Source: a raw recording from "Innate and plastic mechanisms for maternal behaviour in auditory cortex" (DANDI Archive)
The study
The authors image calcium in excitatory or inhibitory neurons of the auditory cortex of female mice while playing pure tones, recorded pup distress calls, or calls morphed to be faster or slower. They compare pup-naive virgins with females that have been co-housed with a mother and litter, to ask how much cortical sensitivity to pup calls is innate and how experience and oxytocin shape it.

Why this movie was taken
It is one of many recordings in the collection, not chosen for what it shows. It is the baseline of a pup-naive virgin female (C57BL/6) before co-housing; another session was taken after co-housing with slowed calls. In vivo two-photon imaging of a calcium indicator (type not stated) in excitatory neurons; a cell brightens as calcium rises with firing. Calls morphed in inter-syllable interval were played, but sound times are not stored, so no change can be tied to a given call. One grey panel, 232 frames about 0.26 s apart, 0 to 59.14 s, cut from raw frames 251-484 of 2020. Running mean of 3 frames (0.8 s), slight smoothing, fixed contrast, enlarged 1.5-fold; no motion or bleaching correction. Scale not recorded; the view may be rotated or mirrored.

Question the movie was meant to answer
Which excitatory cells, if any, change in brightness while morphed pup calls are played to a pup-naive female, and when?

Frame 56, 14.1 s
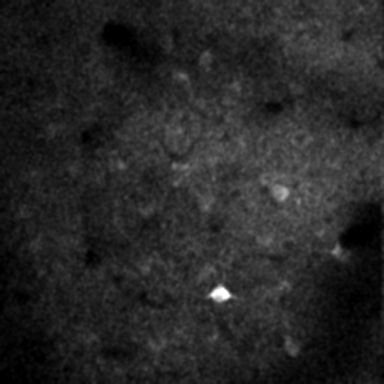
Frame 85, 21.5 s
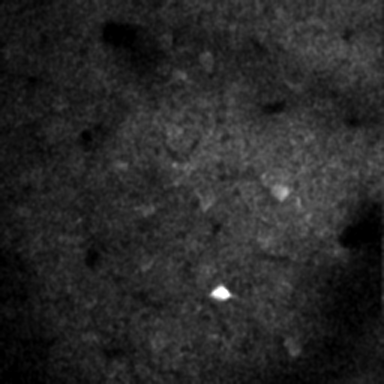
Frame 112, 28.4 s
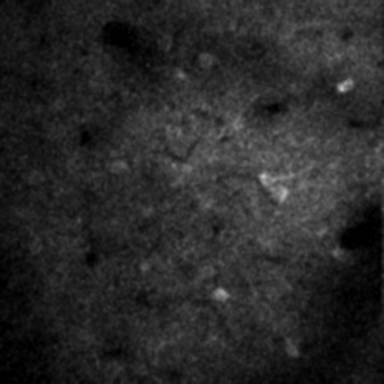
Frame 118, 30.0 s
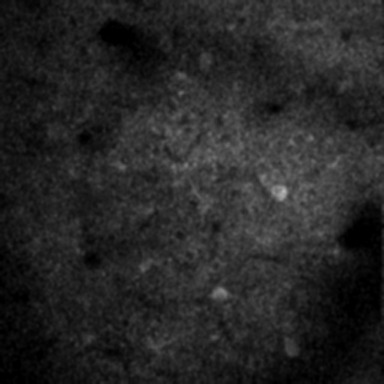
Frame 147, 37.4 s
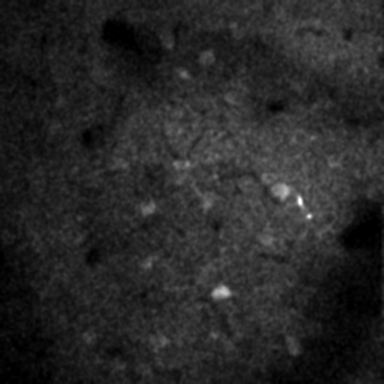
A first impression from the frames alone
A small group of sites recurs six times on a spacing that matches about 40 imaging frames. Seen: joint brightening near 7.7, 18.4, 28.4, 38.4, 48.9 and 58.9 s, with the same core members and a fade within about 2 s. Inference: at about 0.256 s per frame, the mean spacing of about 10.2 s is close to 40 frames, and the full 2020-frame recording would hold about 50 such periods. That is what a frame-counted sound trial would give, and is less natural for an internal rhythm. If so, these are the best candidates for call-locked cells in a pup-naive female, recovered from timing alone although sound times are missing.

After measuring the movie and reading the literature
Few cells fire on a hidden sound-trial clock
In one mouse that had not yet met pups, three cell-like sites in the auditory cortex light up together about every 40 imaging frames, on multiples of 40 in the raw frame count, which most likely marks the experimenters' sound trials, although no sound log or silent control was available to prove it.

What cannot be tested comes first: there is no silent recording, tone recording, stimulus log or full-length trace here, so timing can point to the experiment's trial clock but cannot prove that the pup call is the cause.

What is seen is clear. Three sites brighten together on six of six occasions: a cell at upper right, a cell with visible neurites beside the central dark vessel, and a site up-left of the right-hand soma, which is weak on two of them. Half-rise times give periods of 39.9, 39.9 and 40.2 frames. Ten other hand-picked sites, including the most active cell, do not follow. Because the members were chosen in this clip, patches were also picked on half of the trials and tested on the rest; all four splits held (p 0.0002-0.0022).

The strongest evidence is phase. The rises begin close to raw frames 280, 320, 360, 400, 440 and 480. Two other recordings of the same mouse scan to 40 frames at the same phase. At positions predicted from field offset, the upper-right and vessel cells pass in the second baseline movie on four of five trials each, and the vessel cell is positive on six of six after co-housing. An internal rhythm would not respect file frame numbers. The record adds that all four file lengths equal 20 plus a multiple of 400, which suggests ten 40-frame trials per morph.

Several results go against a wide claim. The third site is weak in one NV57 movie and absent in the other, and the upper-right cell is weak after co-housing. In that last movie a coarse site count preferred 36 frames. NV32 is equivocal, and NV21 and NV60 are negative. The claim therefore covers one mouse of four.

Processing was considered. A three-frame running mean can move an onset by a frame and blur latency, and raw numbering may be off by one, but averaging cannot create a 40-frame period. Six cycles is a short excerpt. Onset-linked motion exists in this clip (rank 2 of 40 phases), but removing it leaves all three cells rising on five of five complete trials. Background also brightens slightly. If trials were separately acquired and joined, the true spacing could differ from 10.24 s; joining would not by itself light a few cells.

Biologically this is ordinary. The source abstract already describes call responses in naive excitatory neurons, and the nearest paper opened, PMC5830453, reports sparse pup-call neurons in naive mice. The source paper could not be opened. What remains is practical: trial onsets missing from this deposit can probably be recovered to a few frames in NV57. The first reader's timing inference holds; its reading as call-locked cells is likely but untested.

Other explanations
1. Trial-locked but not the call: speaker click, trigger or shutter noise, arousal or startle (about 8-10%). For: timing cannot separate these; shift speed at onset ranks 2/40 in this clip. Against: motion regression leaves the rises. Untested without silent or tone trials.
2. Motion, focus or file-joining artefact (about 3%). For: frame-to-frame image difference is raised near onset in this clip (z 1.4-2.1); in rec_15981126 the background difference peaks 1-4 frames before the multiple of 40 (z up to 5.1); background brightens about 1 unit here, global rise p 0.006. Against: background differences in the main clip reach only z 1.9, spread over phases 0-4, with no single-frame jump; cell- and dendrite-shaped responses in a few sites. Joined acquisitions could falsify the 10.24 s interval but would not by themselves light only those cells. Axial motion not measurable.
3. Internal ~10 s rhythm (about 2%). For: six cycles. Against: same file-relative phase in 3 recordings of NV57.
4. Chance (under 1%). Against: split-half and predicted-position tests.

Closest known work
Nearest opened: PMC5830453 (passages): pup-call-active A1 neurons in naive mice and mothers, found by Fos tagging and targeted patch; calls A1 responses sparse. Same: sparse pup-call cells in naive females. Differs: electrical recording, no morphed intervals.
PMC7677212 (source, not openable): same animals and question.
PMC9347310 (passages): same layer 2/3 cells imaged across days; complex sounds more stable than tones. Differs: no pup calls or co-housing.
PMC11538960 (passages): two-photon at 4 Hz in young mice, five syllables x 10 presentations, 5 s interval; similar repeated-trial design, different lab, age and calls.
PMC13321355 (passages): background on maternal plasticity.
PMC7459331 (abstract only): about 5% of layer 2/3 cells reliably burst to a trained sound.
Left as new: only that trial times missing from this deposit can be read from a few cells of NV57.

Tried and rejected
Right-edge vessel cell and bright spots lower-right of the soma as members: rejected (p 0.61-0.82). Lateral motion as the source of A-C: rejected by regression, though some onset-linked movement is present. NV21 periods of 34 and 45: two methods disagree, not believed. NV32 and NV60 every-trial counts peaking at phases 21 and 24: few patches, treated as noise. My earlier statement that A never saturates was wrong. Sites first picked in rec_15981121 beyond A and B fail the every-trial test (p 0.13-0.38). Morph tuning from amplitudes: not possible without stimulus order. Fold of all 2020 frames: not possible.

